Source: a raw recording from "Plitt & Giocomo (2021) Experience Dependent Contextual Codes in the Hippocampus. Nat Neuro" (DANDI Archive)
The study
Head-fixed mice ran along virtual-reality linear tracks whose appearance could be blended between two extremes (morph 0 and morph 1), while hippocampal CA1 was imaged by two-photon microscopy through an implanted cannula. Rare morph mice trained largely on the extremes; frequent morph mice saw all morphs equally often. The authors ask how prior experience bears on CA1 coding of position and context.

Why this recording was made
It is one of many sessions collected for that comparison, not chosen for any event. Awake male wild-type mouse R6, rare morph group; CA1 pyramidal cell layer; neurons express jGCaMP7f (AAV1-syn), brighter as calcium rises when a neuron fires. Left: fluorescence. Right: same field, rise above each pixel's median in this clip divided by local noise; active cells are bright spots, fine speckle is noise. The clip runs 0 to 44.95 s (140 frames, about 0.32 s each; 5 raw frames averaged, pixels binned 2x2, frames rigidly aligned, smoothed over neighbouring frames), so brief events are blurred and steady activity is lost on the right. Contrast is fixed; scale not recorded; view may be rotated or mirrored. No aligned behaviour record exists, so running, position, morph and reward are unknown.
Question: which cells in the field change in brightness, when, and how is that activity distributed across space and time?

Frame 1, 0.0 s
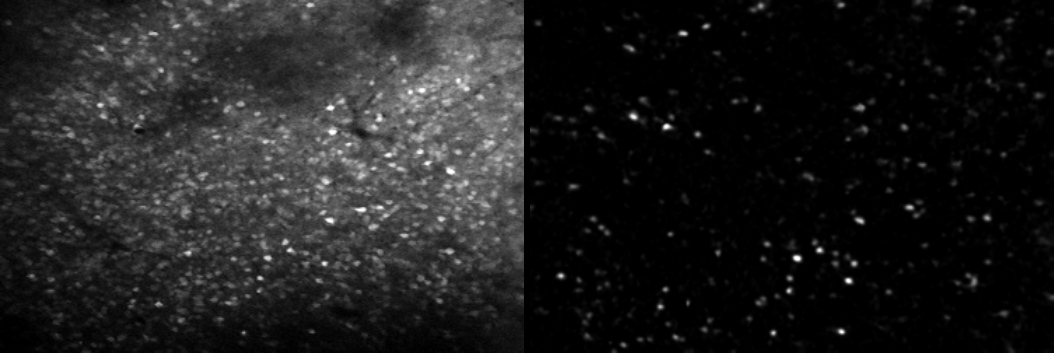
The cell bodies of CA1 pyramidal neurons form a thin, tightly packed sheet, and here hundreds of them lie in one optical plane, interrupted by a dark branching gap that is probably a blood vessel. Each neuron combines input from CA3 and entorhinal cortex. When it fires, calcium enters through voltage-gated channels and jGCaMP7f brightens, then fades over a fraction of a second or longer, so the signal follows spike bursts with a lag. In other work, many CA1 cells fire at particular places, inhibition keeps most others quiet, and neighbours in the sheet often prefer unrelated places. The study asks how prior experience shapes that code; this clip, without behaviour, can show only which cells are active and when.

At the start, a sparse minority of cells is above its own median. These cells are scattered across the sheet, with a loose group of strong ones in the lower middle and a few beside quiet neighbours in the close-up. Many somata that are bright in raw fluorescence have no strong counterpart in the activity map, so their brightness probably reflects high indicator expression or steady calcium rather than a new transient. Some active cells may already be decaying from earlier firing; one frame cannot separate rise from fall.

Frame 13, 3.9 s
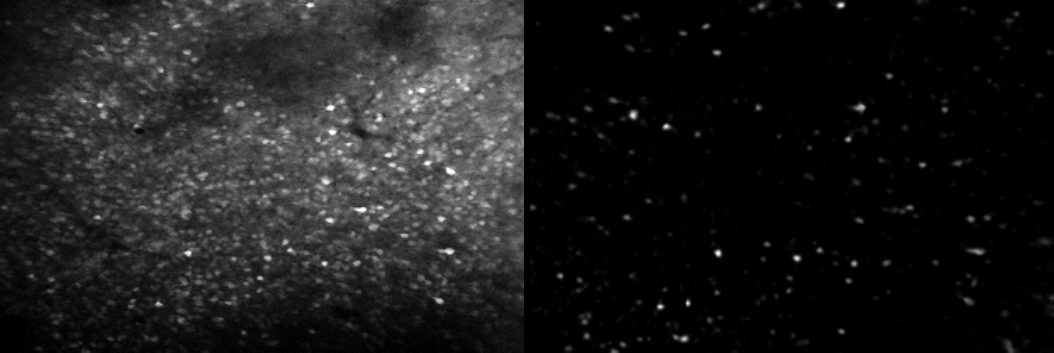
The active set is turning over cell by cell: neurons active at the start fade while others, elsewhere in the sheet, begin to fire. Most of the strong lower-middle group dims over the four seconds, which settles the earlier doubt: those cells were mostly at or past their peak at the start. The decline is uneven, since the strongest still holds about 70% of its starting signal at 3.9 s and another rebrightens briefly near 3 s. In other neurons, jGCaMP7f falls by half within a few tenths of a second after brief firing (PMC10060165), so these cells probably kept firing at a declining rate or were clearing a large calcium load.

New transients are staggered. One neuron near the top edge of the layer brightens by 1.3 s, and another, left of the fading group, climbs from about 2.6 s and is strong by 3.6 s. An elongated source farther right rises from 3.2 s and brightens in raw fluorescence too; it may be adjoining somata or a soma with a process. A few cells stay elevated throughout. Onsets are scattered, with no visible wave, as expected if neighbours receive different drive, though place tuning cannot be tested here.

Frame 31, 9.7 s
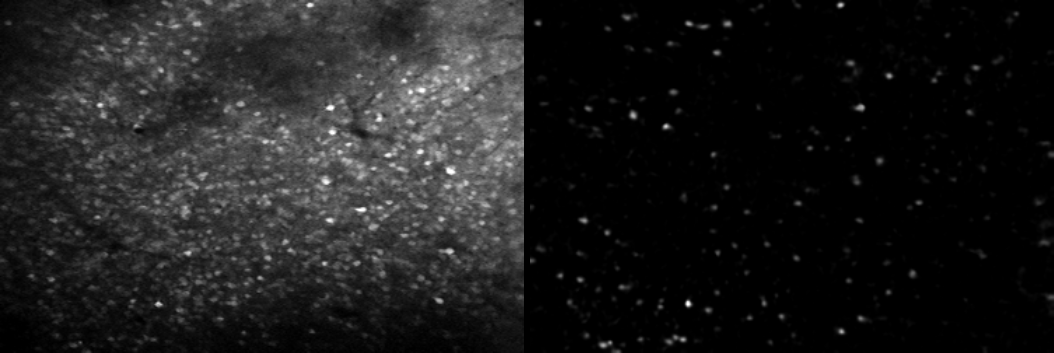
Individual CA1 neurons keep entering and leaving the active set on their own schedules, and some fire again before their earlier calcium has cleared. In the close-up, one neuron goes from faint to strong within about a second, peaks near 5.8 s, then dims over the next four: rapid calcium entry, then slower decline, probably stretched by continued weaker firing. A cell below and to its left peaks later, at 7.8 s. Of two nearby cells at the top of the close-up, one peaks at about 4.5 s and slowly fades, while the other dips and rebrightens by 8.4 s, suggesting a second bout of firing.

The neuron that was strong at 3.9 s and the elongated source both fade. Near the lower edge, one of two neighbours dims steadily to about a third of its earlier signal, while the other dips near 5.8 s and then becomes stronger than before. Strong signals are fewest around 7 s; by 9.7 s other scattered cells have appeared, including a pair near the top edge that rises at about 8 s. Even so, many of the cells that were active early are still active, so turnover is gradual. Changing position or internal state could drive it, but neither is known here.

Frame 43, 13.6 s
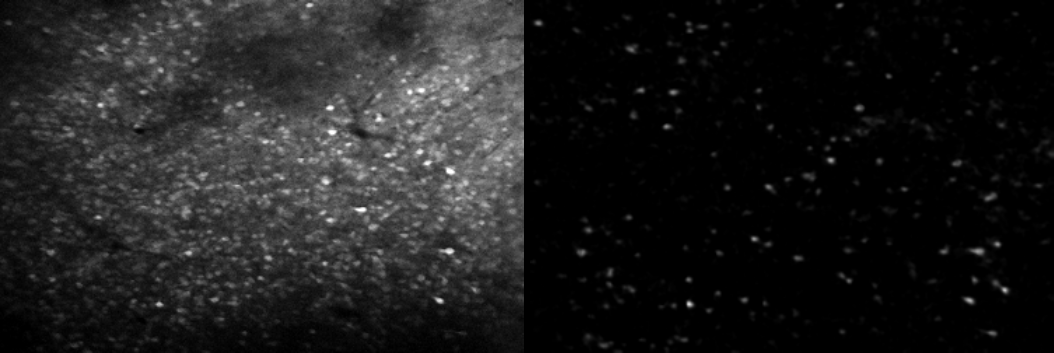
The active set is now being replaced much faster, shifting toward the lower right of the sheet as neurons there begin to fire and many in the lower left go quiet. Until about 12 s the population still closely resembled that at 9.7 s; by 13.6 s the resemblance has roughly halved, so many cells are changing within the same two seconds. One soma in the close-up rises within about 0.6 s by 10.3 s and stays elevated past 13 s, longer than a brief burst should last, so it probably kept firing. An elongated source nearby climbs from about 12 s, and cells beside and below it join by 12.6 to 12.9 s. Their closely timed onsets could reflect shared drive, but one episode may be chance.

Meanwhile, the small group along the lower left edge peaks near 10.3 s and fades. A neuron in the upper left peaks near 11.0 s and then declines. The lower-right cells begin while the lower-left ones are still active, with no orderly front between them, which argues against a travelling wave. Broad haze near the right margin, strongest at 10.3 to 11.0 s, is larger than somata. The lower-left tissue shifts slightly against the rest of the field between about 10.7 and 11.6 s, so tissue movement is a likely cause of the haze, although neuropil calcium could add to it.

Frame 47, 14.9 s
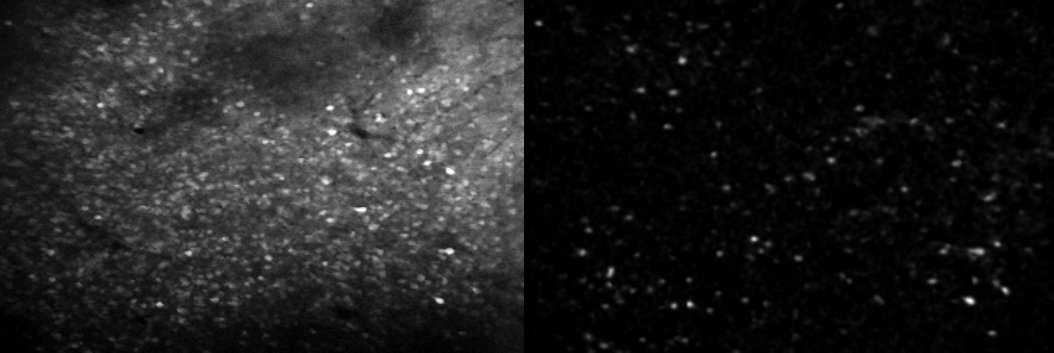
The lower-right neurons hold their activity rather than giving way to a new group, so this episode already outlasts one brief burst. One soma low in the close-up brightens steadily from 13.6 to 14.9 s, implying calcium entry still outpaces clearance, probably through continued firing. The elongated source and the cell at its upper right change little, while a fainter cell left of the brightening soma gradually rises and a pair farther left fades. Even within this cluster, then, cells follow different time courses, which weakens the case for one shared drive.

Elsewhere, a neuron in the upper left and one in the lower centre strengthen. A lower-left cell also brightens while a strong neighbour dims slightly, so the earlier shift to the lower right was only partial. From about 14.2 s a weak, grainy rise spreads across the field, and an arc beside the vessel, already faint at 13.6 s, strengthens. Raw fluorescence between the active cells rises by about 4% over the same second, so this is more than display noise. These signals are not soma-shaped and could be neuropil calcium or slight focus or tissue movement, so I would not count them as cells firing.

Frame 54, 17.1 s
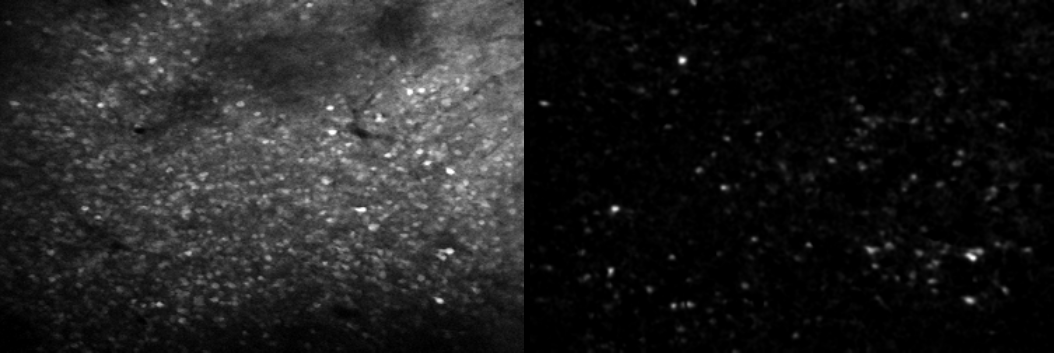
Within the lower-right group, activity is passing from some cells to others rather than rising or falling together. Just below the elongated source, a separate soma emerges around 15.2 s and climbs over about two seconds until it outshines its neighbour, which dims slightly. Its slow rise suggests repeated firing that adds calcium faster than it is cleared. Touching sources with different time courses are probably separate neurons. Meanwhile, the cell at the elongated source's upper right fades, and the low soma that was still brightening at 14.9 s is now declining. Cells farther left in the group strengthen from about 16.2 s.

Elsewhere, a left-side neuron switches on by 15.5 s and keeps strengthening, and the upper-left neuron continues to brighten, while the lower-centre one declines gradually to less than half its peak by 17.1 s. These distant, opposite changes again argue against one common drive to all cells. The grainy rise across the field grows until about 16.5 s, when raw fluorescence between the active cells is about 7% above its 13.6 s level, and partly subsides by 17.1 s. It still lacks soma shape. So broad a rise could be neuropil calcium or a slight change of focus, and the movie cannot separate them.

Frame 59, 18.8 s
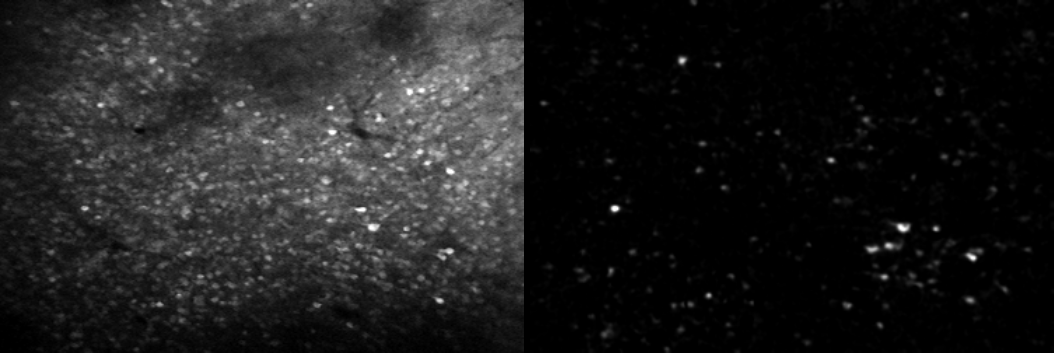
The lower-right activity is now spreading to new neurons left of the earlier leaders, one cell at a time. One soma, nearly silent at 17.1 s, shows a faint crescent at 17.5 s and then climbs steadily to 18.8 s, brightening in raw fluorescence too. The crescent probably reflects calcium rising in the cytoplasm around a nucleus that largely excludes the indicator. A climb lasting over a second suggests a train of spikes rather than one brief burst. A smaller cell to its right follows from about 18.1 s, and one below and to its left strengthens by 18.8 s.

The soma below the elongated source stays strong while the low soma keeps dimming, so recruitment and decay overlap. Clustered onsets would fit partly shared input, but cannot establish it.

Far away, the left-side neuron strengthens further as the upper-left one declines. The grainy rise has largely cleared while these somata remain bright, which supports treating it separately from their firing.

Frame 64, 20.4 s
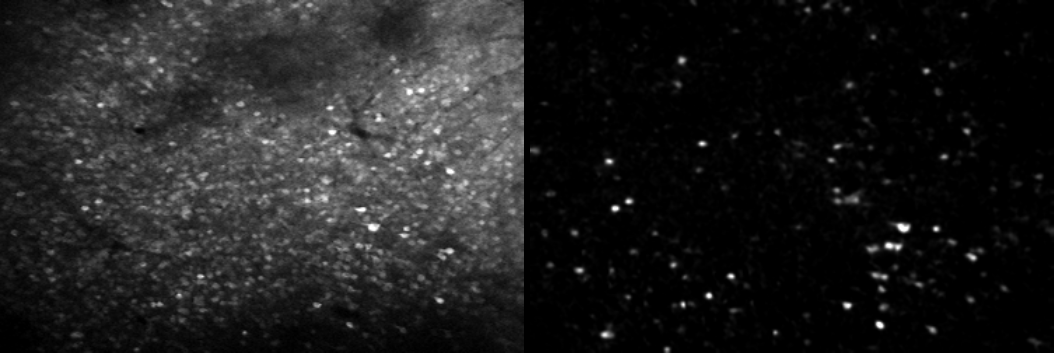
The active set is widening again: neurons across the left and lower parts of the sheet start firing while the lower-right group stays active. The fastest new transient is in a soma at the lower edge of the close-up, faint at 18.8 s, strong by 19.4 s and still strong at 20.4 s, so brief calcium entry was probably followed by continued firing. Higher up, a soma touching the right side of one recruited earlier climbs more slowly, while the source at the far right of the group keeps fading.

On the left, one neuron strengthens from about 19.4 s and another switches on at 20.0 s, beside the left-side cell that was already active and now dims slightly. Several lower-left cells also strengthen as the upper-left neuron declines. These staggered onsets in separate places fit individual drive better than a spreading front.

A wedge-shaped patch upper left of the group rises gradually; it is broader and dimmer than neighbouring somata, so it may be processes or an out-of-focus cell.

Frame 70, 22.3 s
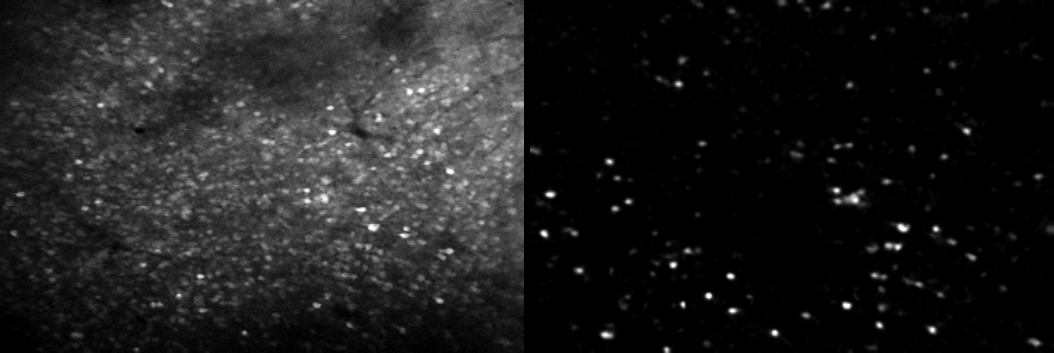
Firing spreads to neurons at the upper left of the lower-right group and to others across the left and lower sheet, while the lower-right group itself passes its peak. The wedge-shaped patch gains a compact, soma-sized core from about 21.3 s that keeps strengthening to 22.3 s, and raw fluorescence rises there too. This makes at least one in-focus active cell more likely than an out-of-focus one, with the dim fringe perhaps its processes or neighbours. A separate soma at its upper left brightens sooner, by about 21.0 s, then holds.

Meanwhile the touching pair in the lower-right group dims gradually, as does the fast-rising soma at its lower edge, so calcium clearance now probably exceeds entry as their firing slackens. The bright soma above the pair barely changes, so the group is not silenced as a whole.

Two neurons near the left edge begin to rise at about 20.4 s and are strong by 21.3 s, while the trio farther in mostly fades. In the upper left, one cell rises as the neighbour above it declines. Such opposite changes in near neighbours again favour cell-specific drive.

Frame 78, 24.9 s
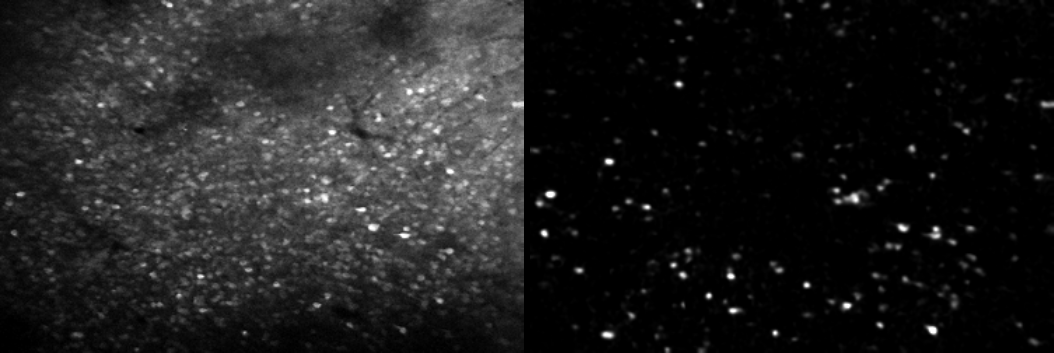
Recruitment continues within the lower-right group even as more of its established cells decline, so its activity is being handed on rather than shut off. Just beneath a small active soma there, a flattened source emerges by 23.3 s and strengthens to 24.9 s while the soma stays active. Raw fluorescence brightens too, so this is probably a second neuron or a process crossing the plane. The touching pair nearby keeps fading.

Low in the close-up, a soma faint at 23.3 s becomes strong by 24.6 s, as the neighbour below it dims. Its climb of over a second suggests repeated spiking. A small cell right of the wedge-shaped patch appears by 23.6 s and strengthens, whereas the patch's core has stopped climbing and begins to dim.

On the left, the two edge neurons remain active, probably through continued firing, and a cell farther in switches on as its neighbours fade. A bright bar at the right margin could be an alignment edge effect, so I would not count it as a cell.

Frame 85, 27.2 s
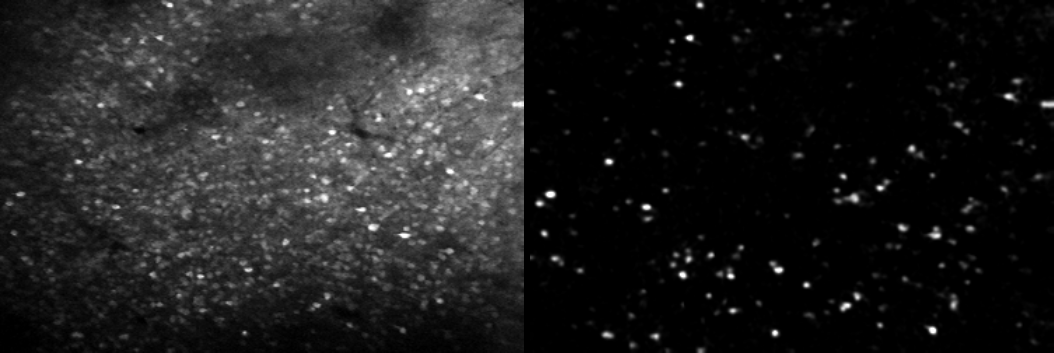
Firing is now more widespread than at any earlier moment in the clip, and it spreads to the upper right of the sheet while several lower cells quiet, again one neuron at a time. The number of clearly active cells peaks near 26 s, with strong ones in every part of the field, though they remain a minority. At the top right of the close-up, a source with a short tail climbs steadily from 24.9 to 27.2 s, and raw fluorescence rises too. This implies calcium entry outpacing clearance for about two seconds, probably through repeated spiking; the tail may be a process or a neighbour. The small cell right of the wedge-shaped patch also strengthens, as does one at the patch's upper left, while its core dims slightly.

The flattened source stays bright as the small soma above it fades. Their separate time courses support two sources rather than one cell. An irregular patch above and to their right emerges from 25.9 s, possibly processes or overlapping cells.

Far away, a neuron near the top edge switches on by about 25.5 s, and one in the lower centre strengthens soon after. A strong cell at the lower-left edge meanwhile declines. Widely separated onsets and declines fit cell-specific drive, with no visible front.

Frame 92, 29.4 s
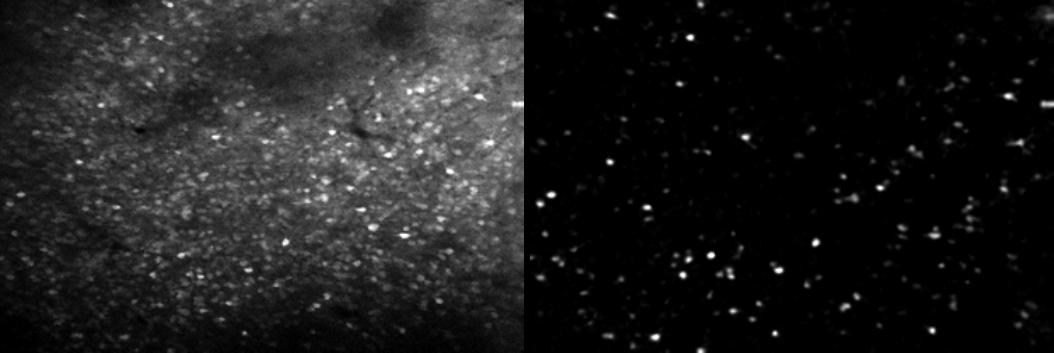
The lower-right group is losing activity while neurons in the lower centre, upper middle and right side gain it, so the active set is being redistributed rather than simply growing. Two lower-centre somata, one weak and one already rising at 27.2 s, climb for about another two seconds and are strong by 29.4 s; both also brighten clearly in raw fluorescence. That pace suggests spike trains adding calcium faster than it clears. A neuron in the upper middle strengthens over the same period, far from both.

In the close-up, a paired source at the lower left, an elongated one low down and the wedge-shaped patch's core dim gradually, probably as firing slackens and calcium is cleared. The flattened source loses about a quarter of its signal. Meanwhile a source at the top right, with a process-like extension, rises steadily, and a small source emerges beneath a fading soma by 28.5 s.

One left-edge neuron, which has been declining since about 25 s, is now weak. Late haze in the upper right corner lacks soma shape, so I would not count it as firing.

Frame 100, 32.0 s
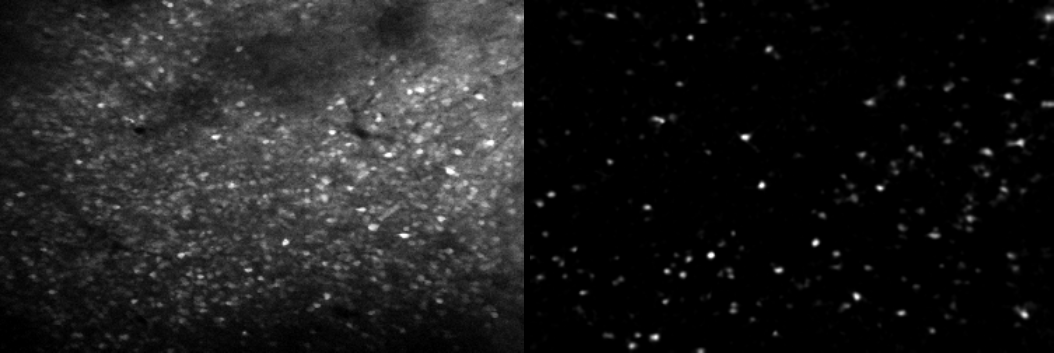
Firing is slackening in neurons along the left edge and several in the lower sheet, while new cells join in the middle, upper and right parts. The clearest recruit is a soma in the centre of the close-up: silent at 29.8 s, faint by 30.4 s, strong by 31.7 s and then level. This climb over about 1.3 s suggests a spike train, and no immediate neighbour rises with it, as expected if its drive is cell-specific.

An elongated source at the upper left of the close-up also strengthens, as do a neuron near the top edge, one in the lower-right corner and another right of the lower centre. The upper-middle neuron stays bright while the thin line leaving it, probably a dendrite, dims.

In the lower centre, one soma holds steady as several neighbours fade, so it probably keeps firing while they clear calcium. Of the two long-active left-edge neurons, one is now dim and the other has fallen to less than half its peak. These scattered, overlapping changes again show no travelling front.

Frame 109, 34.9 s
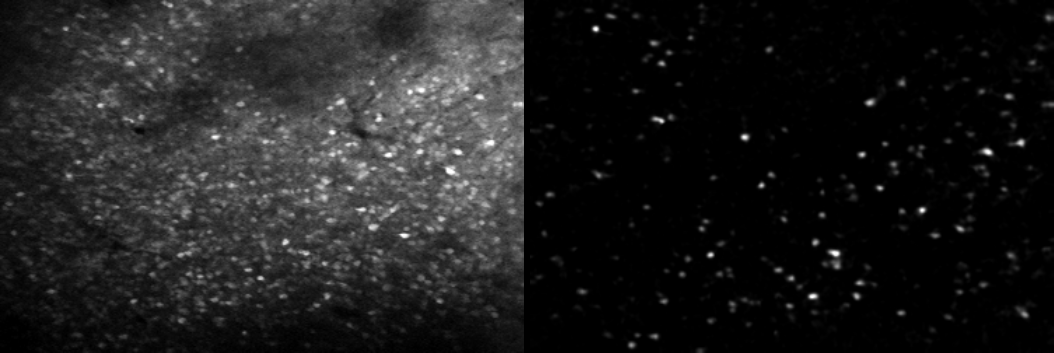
Activity passes to new neurons in the lower-right group and upper left while many cells that led at 32.0 s begin to dim. At the left of the close-up, a dim soma becomes strong by 33.6 s and then holds, with a broader, dimmer source just beneath it rising almost together. This could be a neighbour sharing some input, or a process of the same cell. A soma near the centre of the close-up climbs more gradually through 34.9 s, which suggests sustained spiking, and one at its lower left starts around 33.6 s and is strong by the end.

The soma immediately above the first pair fades as they brighten, as does another strong cell low in the group. The isolated mid-field neuron recruited by 31.7 s also dims from about 33.5 s, probably clearing calcium after its bout.

Far away, an upper-left neuron switches on within about half a second near 34.0 s, and several weaker cells rise near it. Local clustering therefore coexists with distant onsets, without a visible front.

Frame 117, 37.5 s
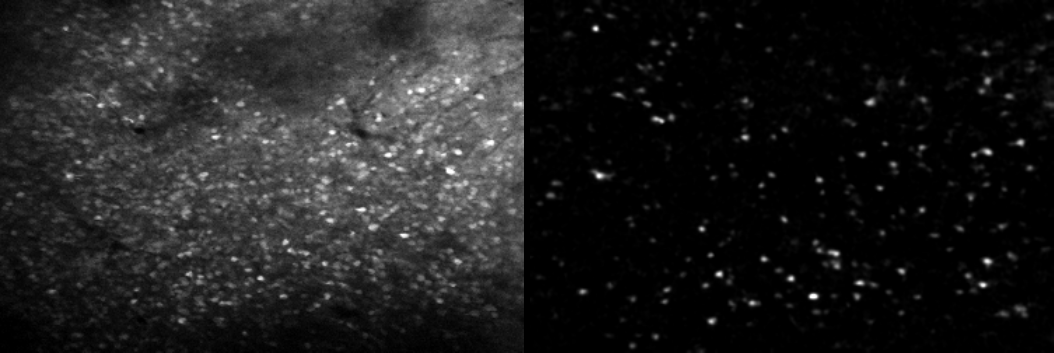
Firing passes to neurons in the lower right and along the left side as several cells that led at 34.9 s clear their calcium. Low on the right of the close-up, one soma is barely detectable until 35.9 s and strong by 37.2 s. Another just below it, already dim, climbs over the same period and then levels off. Their closely timed rises could reflect some shared input, but a soma farther left climbs more slowly through 37.5 s, and the central soma fades throughout. Climbs lasting about a second suggest spike trains.

The soma that rose together with the broader source beneath it declines steadily through this interval, whereas the broader source holds its signal and rebrightens slightly near 36.5 s. That divergence makes two neurons with partly similar timing more likely than one cell and its process.

On the far left, a source with a short tail, weak at 34.9 s, is strong by about 36 s and holds; two lower-centre somata also strengthen. The isolated mid-field neuron keeps dimming. Faint upper-right graininess near 37.5 s lacks soma shape, so I would not count it as firing.

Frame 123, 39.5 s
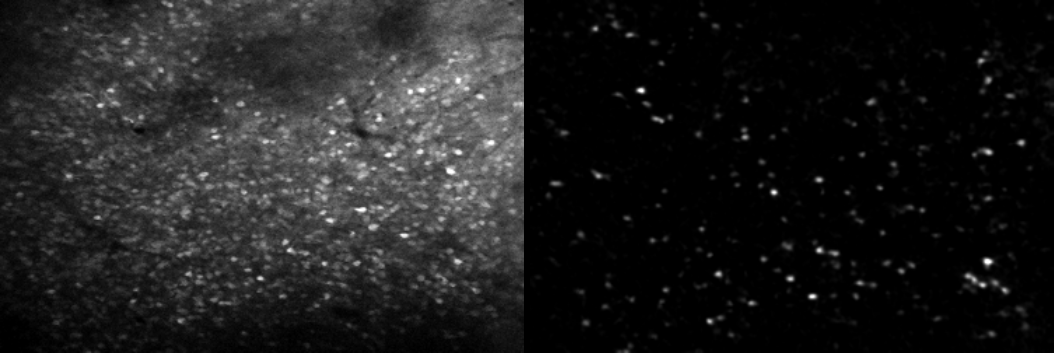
Activity builds in a compact row of cells at the far lower right, while several lower-sheet neurons and the left-side source with a tail decline. One soma in the row is already firing, and a dimmer cell on its left strengthens first. A source between them emerges by about 38.5 s, then two on the right, faint by 38.8 to 39.1 s and clear by 39.5 s. The original soma dims as these join, whereas one just above it brightens until about 39 s and holds. Sustained spiking probably feeds each climb. The clustering could reflect partly shared input, but the row does not fill in strict order, since the soma within it was active before its left-hand neighbours strengthened, so this is not clear evidence of a travelling wave.

Farther left in the close-up, a strong soma fades from 38.2 s as weaker cells appear on both sides, and a nearby pair also dims.

Activity is not confined to the row. Far away, an upper-left neuron that was weak at 37.5 s climbs steadily and is strong by 39.5 s, and a mid-field one, silent at 37.5 s, rises from about 38 s and is strong by 39.5 s.

